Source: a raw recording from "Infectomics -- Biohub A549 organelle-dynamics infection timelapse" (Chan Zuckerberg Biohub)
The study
Live human lung adenocarcinoma cells (A549) carrying a fluorescent organelle reporter were filmed in 3D on Mantis, a combined label-free and light-sheet microscope, either uninfected or infected with Zika or dengue virus (MOI 5).

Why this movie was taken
It is one of 12 uninfected control fields (no virus or vehicle added) for comparison with the infected wells; nobody chose it for what it shows. Top panel: fluorescence, green = SEC61B (endoplasmic reticulum). A viral sensor (magenta) is listed, but this well shows only background there, so its cells appear to lack it. Bottom panel: label-free phase of the same field, one plane. 0.170 µm per pixel; 50 frames, 30 min apart, from 4 to 28.5 h after the other wells were infected (taking the archive's 'hours post perturbation' as the first frame). The fluorescence is a projection that may miss part of the cells' depth, shown with gamma 0.7 and fixed contrast; the brightest parts can saturate. Bleaching, drift and focus are uncorrected. Fields of one well can overlap, so they are not independent replicates.

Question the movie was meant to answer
How do the endoplasmic reticulum signal, cell shape and cell behaviour look over about a day without virus, and what, if anything, changes?

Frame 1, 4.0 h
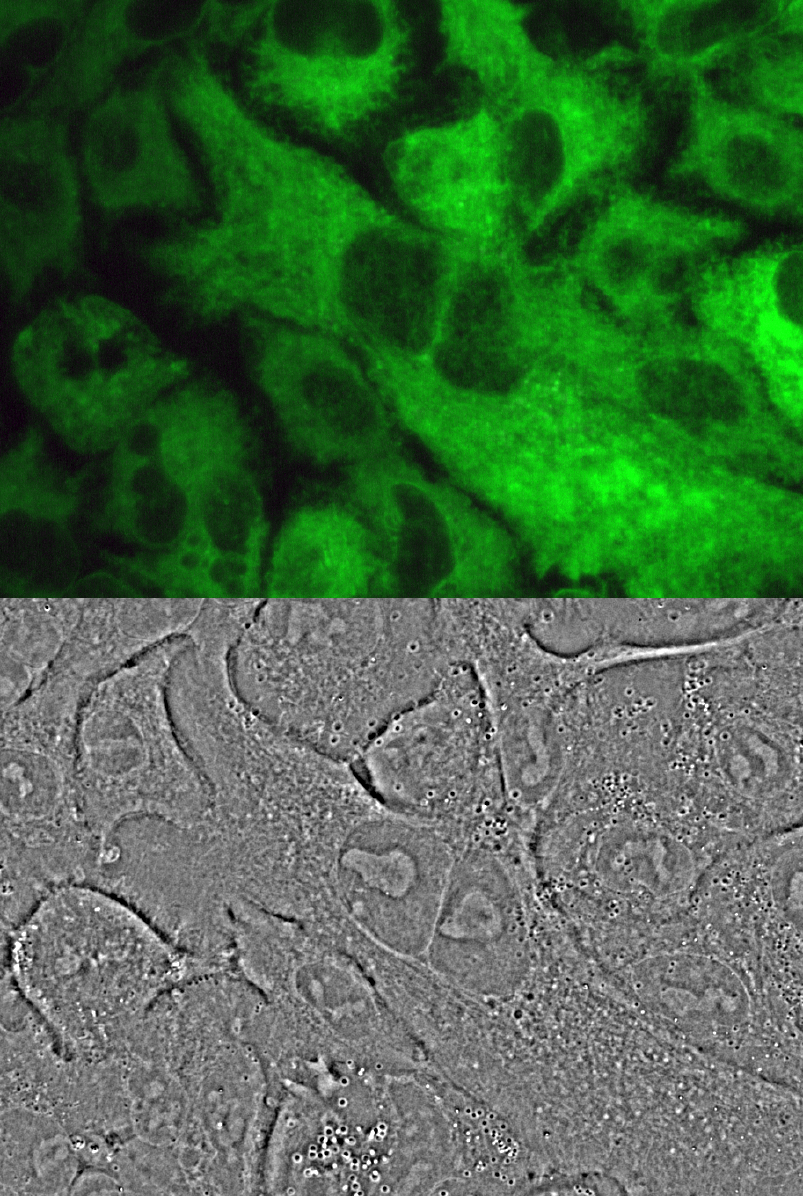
These are A549 cells, a human lung adenocarcinoma line with alveolar type II-like traits, growing as a crowded, flat layer. SEC61B is a tail-anchored subunit of the ER translocon, the channel through which new secretory and membrane proteins enter the ER, so the reporter maps ER membrane rather than translocation activity. Zika and dengue viruses translate and replicate on this membrane and remodel it in other work; this uninfected well shows how far ER, shape and behaviour vary without them.

At 4 h most cells are well spread and in interphase. Their ER fills the cytoplasm, densest around nuclei and finer toward ragged edges, and it spares the nuclei, some of which carry a faint rim where the ER continues into the nuclear envelope. Phase shows prominent, irregular nucleoli, consistent with active ribosome production, and clusters of refractile granules that are probably lipid droplets or other vesicles. Reporter level differs greatly between neighbours, probably through expression and cell thickness.

Two large nuclei press together in one broad expanse of cytoplasm, either a binucleate cell or two tightly apposed cells. At the left, a compact, thick-edged cell has irregular ER-free gaps and no clear nucleus; it may be in mitosis, which later frames can test.

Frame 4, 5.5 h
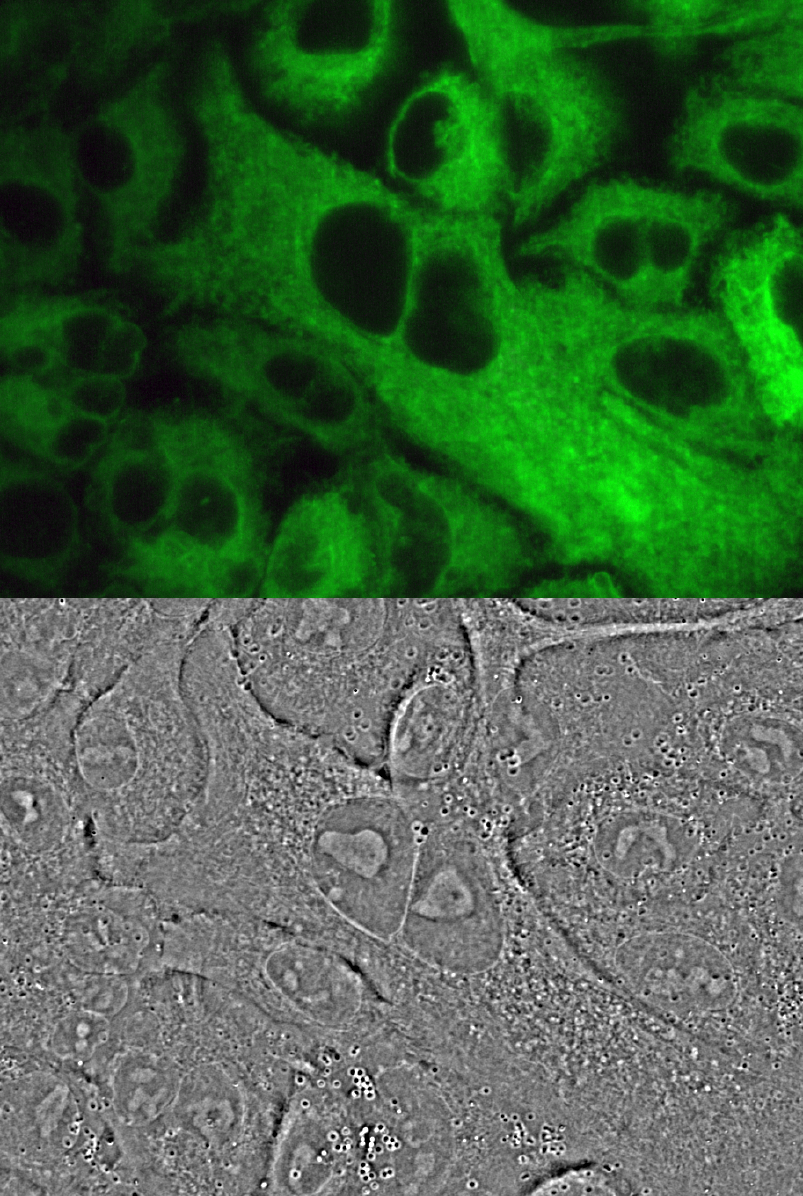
The compact cell at the left was indeed in mitosis. By 4.5 h two rounded, thick-edged daughters lie in its place, so the ER-free gaps seen at 4 h were probably where condensed chromosomes or the spindle excluded ER membrane. The daughters lose those thick edges and flatten by 5 h, as cells do when mitotic cortical tension relaxes and adhesion returns. By 5.5 h SEC61B outlines several rounded ER-free compartments in them, and phase shows small nuclei with nucleolus-like bodies, consistent with ER membrane re-enclosing chromatin and ribosome production restarting. The multiple compartments could be lobed early-G1 nuclei, micronuclei from missegregated chromosomes or, for some, vacuoles.

Elsewhere the cells stay spread and shift only modestly. Nuclei across the field look emptier and sharper-rimmed together, which probably reflects a changed imaging depth rather than ER reorganisation. One right-hand nucleus now shows a deep ER-lined cleft, though phase suggests a single indented nucleus. The large paired nuclei remain apposed, with their cell boundaries unresolved.

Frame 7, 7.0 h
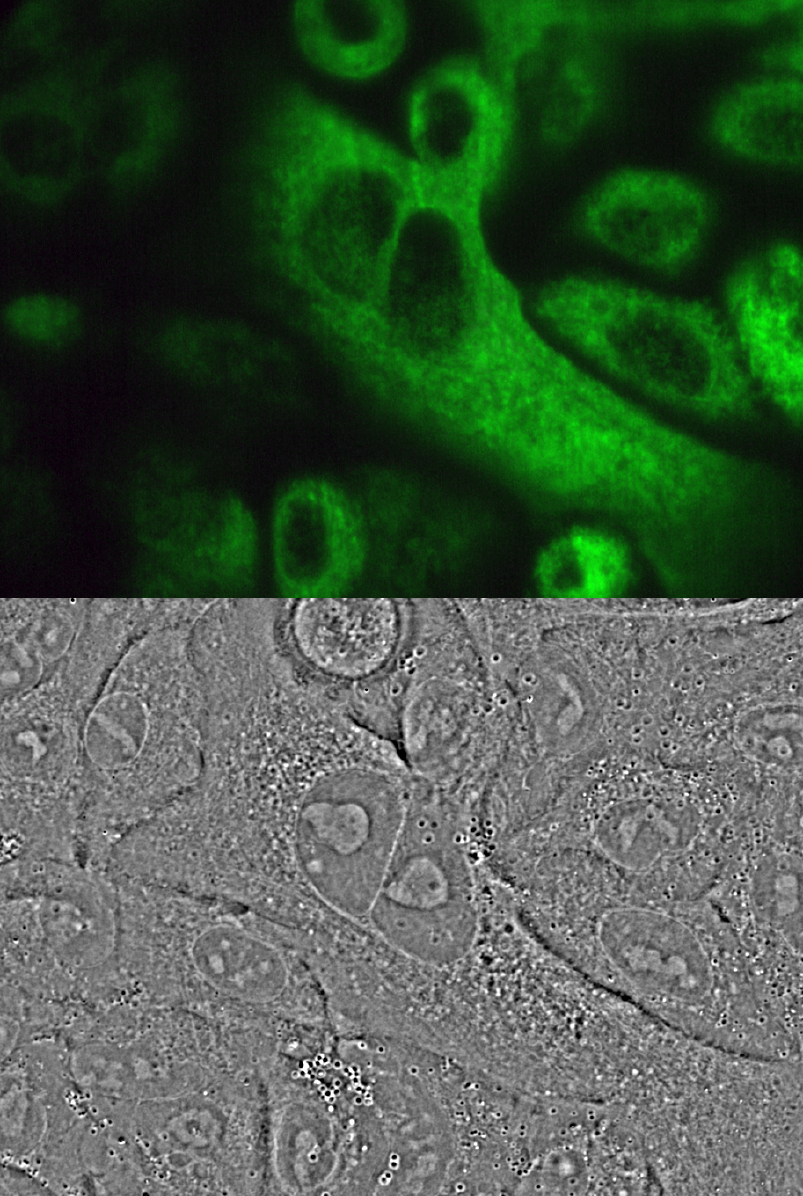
A second cell, at the top edge, has probably entered mitosis. It was spread with visible nucleoli through 6.5 h, but by 7 h it is a sphere with a thick refractile edge and no clear nucleoli, its SEC61B forming a ring around an ER-free centre. Such rounding within 30 min fits rising cortical tension and loosened adhesion at mitotic entry. The chromosomes are unlabelled, so a later division must confirm it.

The apparent shrinkage of the other cells at 7 h is probably not ER loss. Phase still shows them broadly spread, while SEC61B loses thin margins and speckles over nuclei, as expected if the light sheet now samples higher in the layer. The flattest cells on the left fade most.

The right-hand cleft nucleus reads as one ER-free space by 6.5 h, supporting a single indented nucleus. The two large nuclei share ER-filled cytoplasm with no resolved cell border, favouring one binucleate cell.

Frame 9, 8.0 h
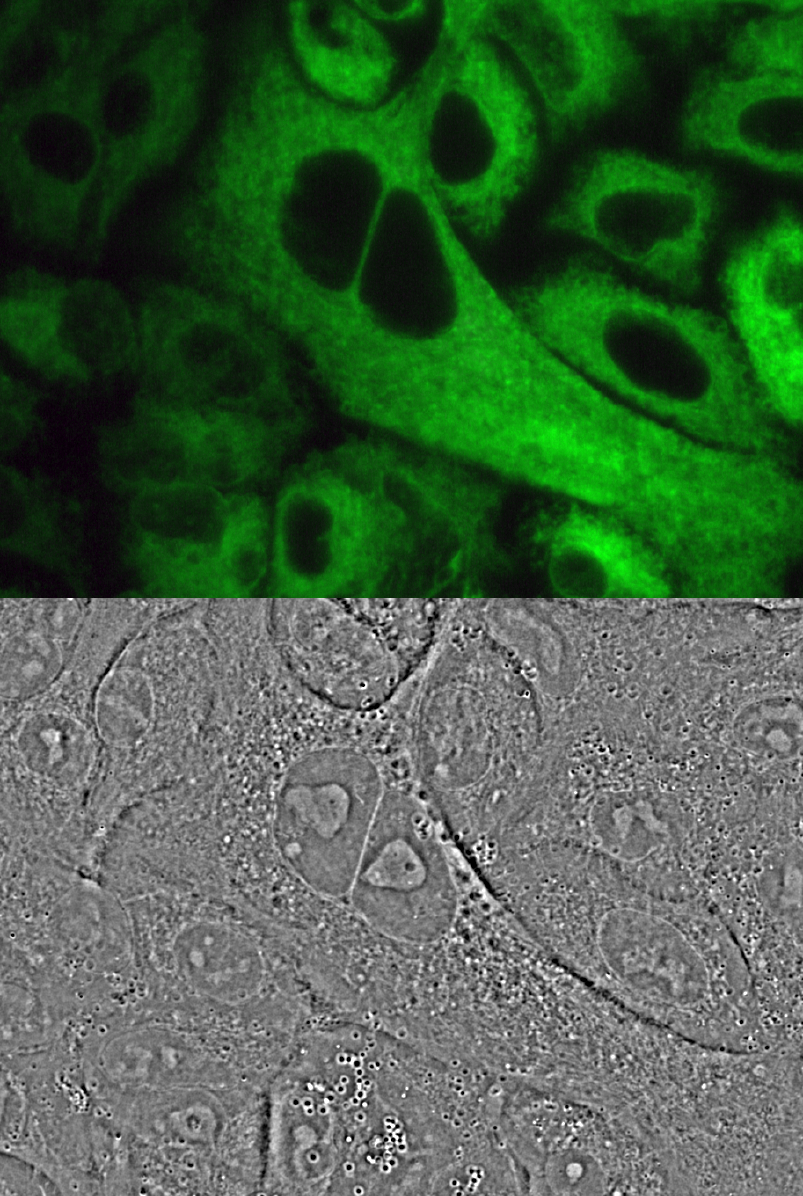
The rounded cell at the top edge has divided, confirming that it was in mitosis at 7 h. By 7.5 h two ER-containing daughters lie side by side, with irregular, refractile edges and small bleb-like bulges in phase, so chromosome separation and furrowing were probably completed or nearly so within 30 min. By 8 h the better-framed daughter has broadened, and SEC61B outlines a curved ER-free compartment where phase shows a probable nucleus. That fits re-adhesion and ER membrane closing around chromatin, although the second daughter is largely out of view.

Across the other cells, thin ER margins return and nuclei look empty again while their phase outlines change little. This recovery supports a shifted sampling depth, not real ER loss, at 7 h. In the large cell, only a thin SEC61B line separates the two nuclei, without the dark gap seen at its border with the right-hand neighbour, further favouring one binucleate cell with two abutting nuclear envelopes.

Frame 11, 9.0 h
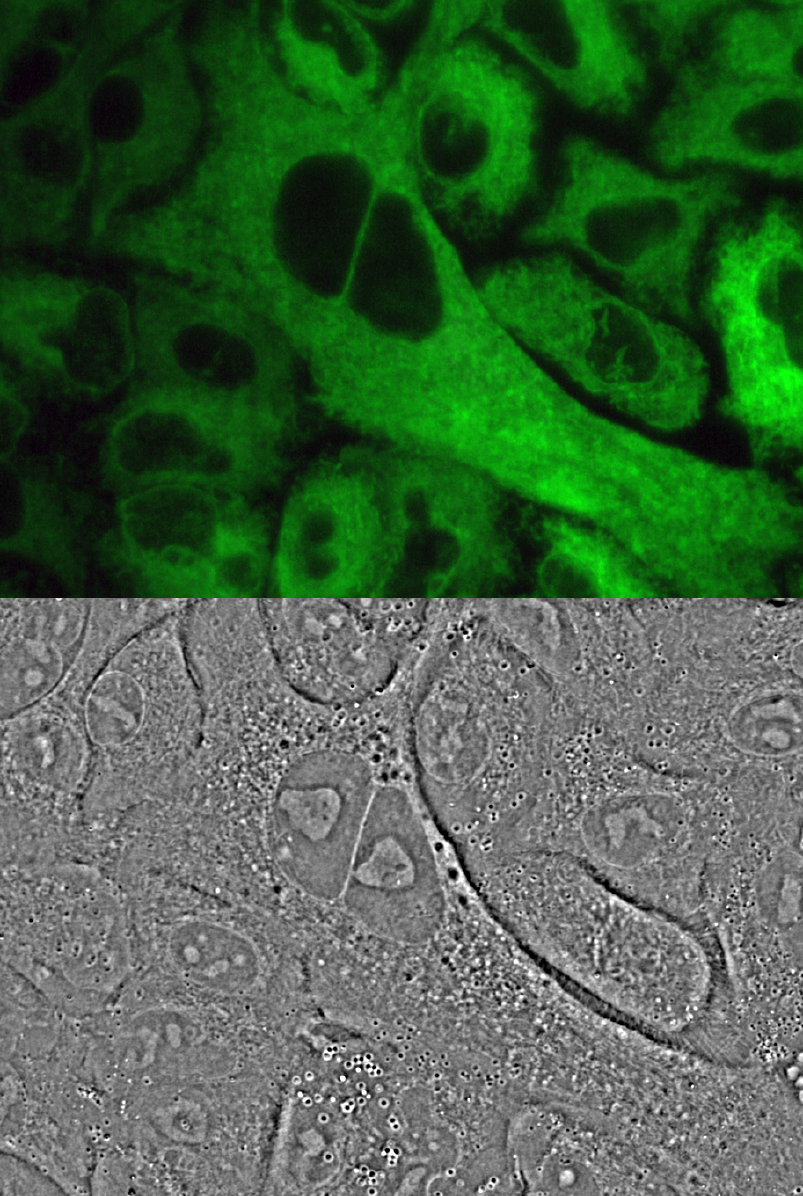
A third cell, beside the large binucleate one, is entering mitosis and has probably reached nuclear envelope breakdown. At 8.5 h it was still spread, with a smooth ER-free nucleus and visible nucleoli. By 9 h SEC61B membranes form an irregular boundary, with folds and branched strands reaching into the former nuclear space, and phase shows coarse granular texture instead of clear nucleoli. This fits chromosome condensation, nucleolar disassembly and torn or folded envelope membrane merging with the ER around prometaphase, though chromosomes and lamina are unlabelled. The cell is also pulling in its margins: its edge has thickened, gaps have opened to its neighbours, and fine striations at its far end are probably retraction fibres. It is still elongated, so rounding is incomplete.

The cell above the binucleate one also shows ER strands across its nucleus, but its nucleoli and nuclear rim persist, favouring envelope folds or overlying ER. In the top daughter, nucleolus-like bodies are clearer, consistent with return to interphase.

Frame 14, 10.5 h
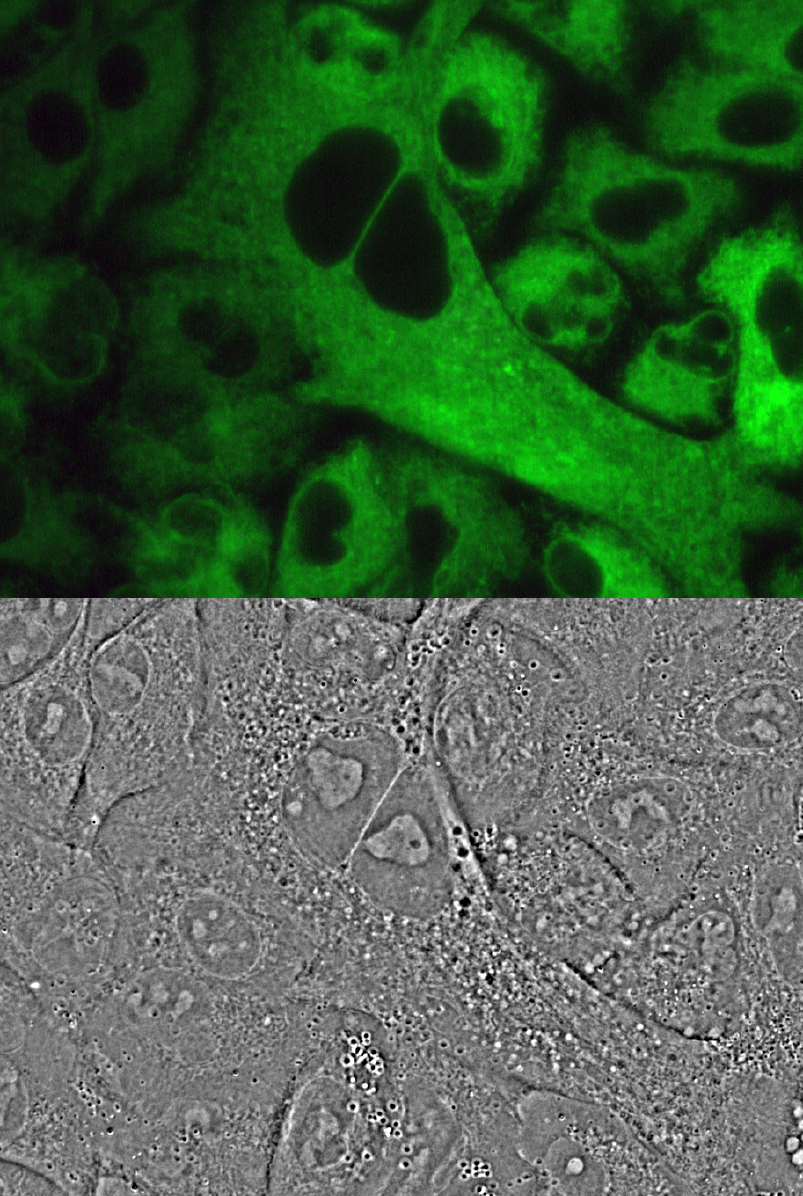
The third dividing cell has completed chromosome separation and furrowing, and its daughters are now rebuilding nuclei and respreading. By 9.5 h it had become two round lobes joined at a narrow waist, confirming mitosis at 9 h and putting the remaining stages up to furrowing within about 30 min. Fibre-like streaks fill the vacated ground, consistent with retraction fibres. By 10 h SEC61B membranes enclose off-centre ER-free spaces in two separate daughters, and by 10.5 h both have broadened and phase shows nucleolus-like bodies in the lower one.

That daughter's single curved compartment at 10 h appears as several lobes at 10.5 h. This favours lobed early-G1 nuclei, as in the first division, although micronuclei or a shifted sampling depth remain possible. A small SEC61B ring, seen only at 9.5 h, could be ER wrapping a vesicle or stray chromatin.

The neighbour with ER strands over its nucleus keeps its nucleoli and now looks clearer inside, arguing against mitotic entry. The binucleate cell's nuclei stay apposed.

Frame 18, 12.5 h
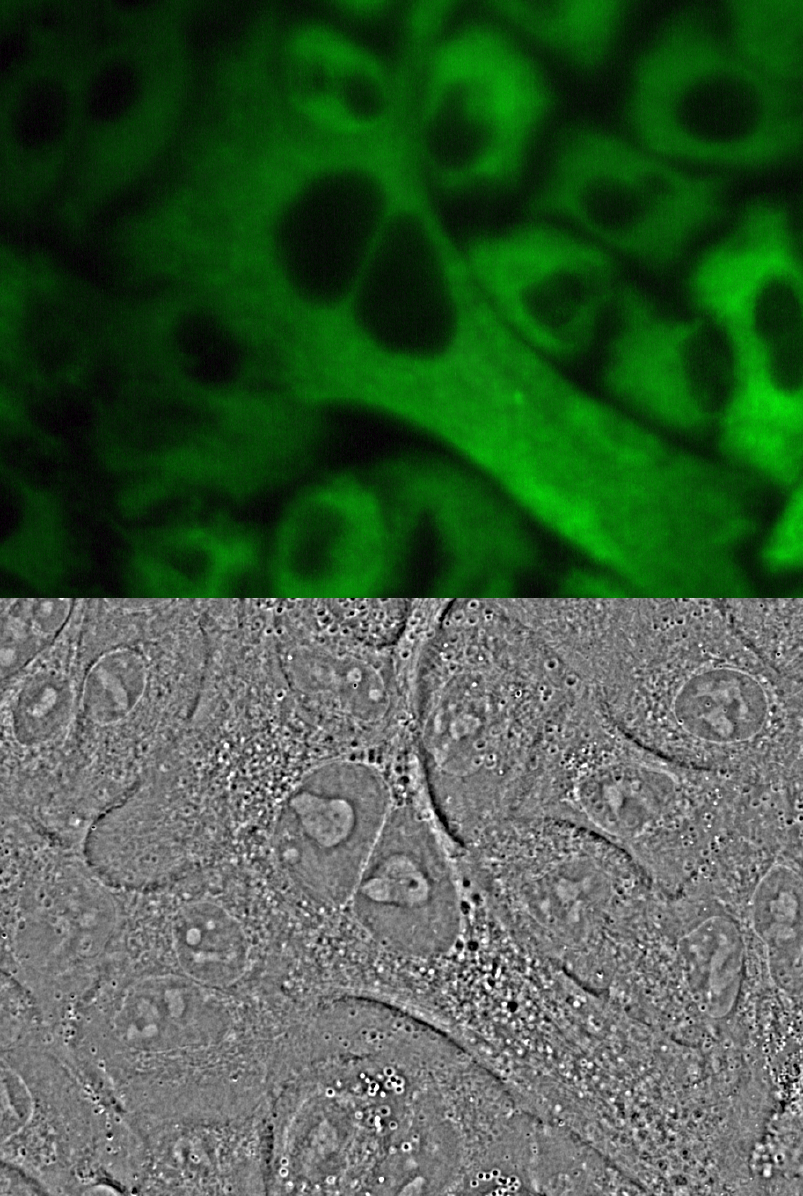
The two newest daughters are consolidating their nuclei and settling into interphase. SEC61B outlines several ER-free lobes in the upper one at 10.5-11 h, but one elongated space crossed by a few strands at 11.5 h and one larger, indented space at 12 h. The lower daughter's lobes open into a single broad compartment by 11-11.5 h. Phase shows nucleolus-like bodies in both by 12.5 h. This favours lobed early-G1 nuclei smoothing out over about 2 h over persistent micronuclei; nuclear import probably drives the swelling. Smoothing is not equally quick everywhere: the older top daughter still has two joined lobes at 12 h.

The binucleate cell keeps its nuclei apposed as they shift a few micrometres toward its lower arm, whose lower edge thickens and draws back from its neighbour, probably through actomyosin contraction. The strand-bearing neighbour retains its nucleoli, so remains in interphase.

The field-wide loss of fine ER texture at 12.5 h is probably defocus, because phase stays sharp.

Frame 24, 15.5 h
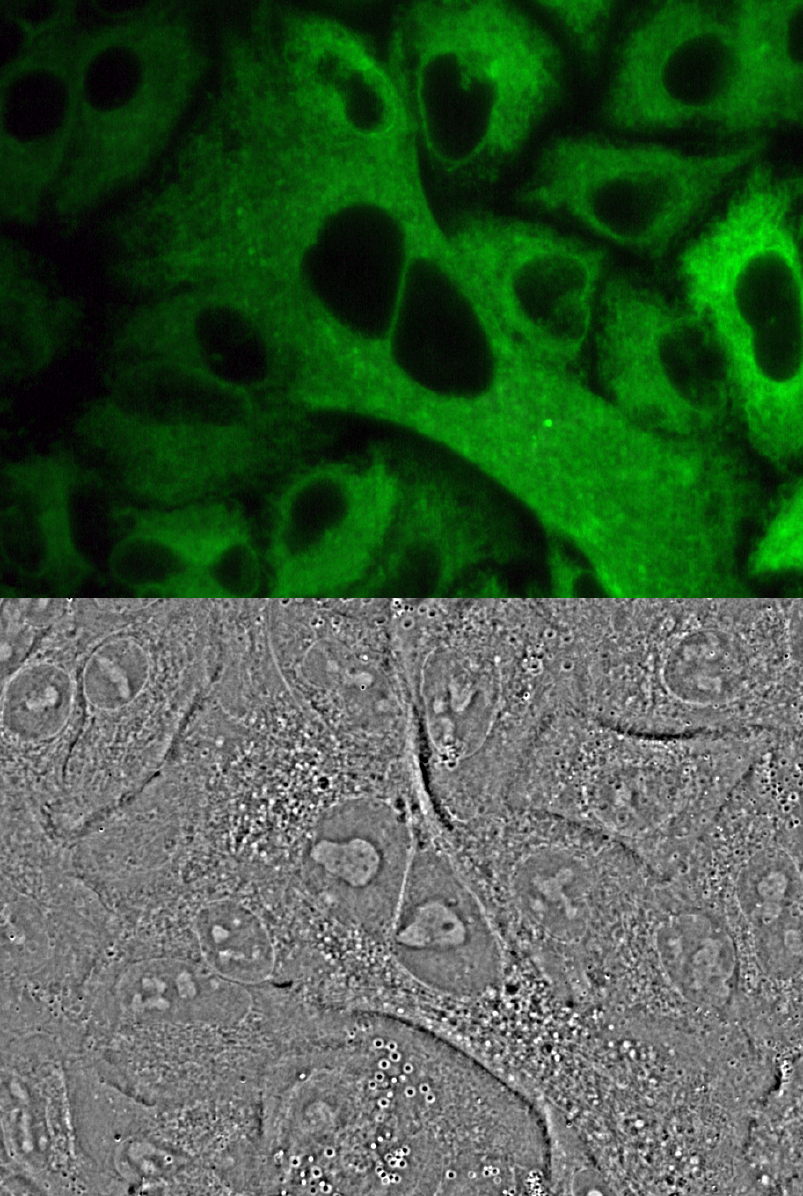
The layer is mainly in interphase, with the newest daughters keeping envelope folds while they rebuild nucleoli. Fine SEC61B strands still cross both of their nuclei at 13-15.5 h, coming and going in places, while phase shows distinct nucleoli. My estimate that the lobes smooth out within about 2 h was therefore too simple: the main compartment merges early, but folds, or ER lying over the nucleus, remain about 5 h after division. The two nuclei above the binucleate cell also stay indented, so this irregularity occurs without virus.

A cell at the lower left border has probably just divided, with its sister out of view. It draws back its margin at 13 h, and by 13.5 h it is compact and thick-edged, with SEC61B membranes curving around narrow ER-free slits and a dense curved body in phase that could be compact chromatin. By 14 h it flattens around a crescent-shaped ER-free compartment, and nucleolus-like bodies follow by 15 h, as in earlier daughters. Brief retraction explains this sequence less well.

The binucleate cell's nuclei move about 6-8 µm further toward its lower arm as a pair, consistent with cytoskeletal forces acting on both, and refractile granules crowd more densely around them. One SEC61B punctum persists in the arm, possibly a compact ER whorl or reporter aggregate.

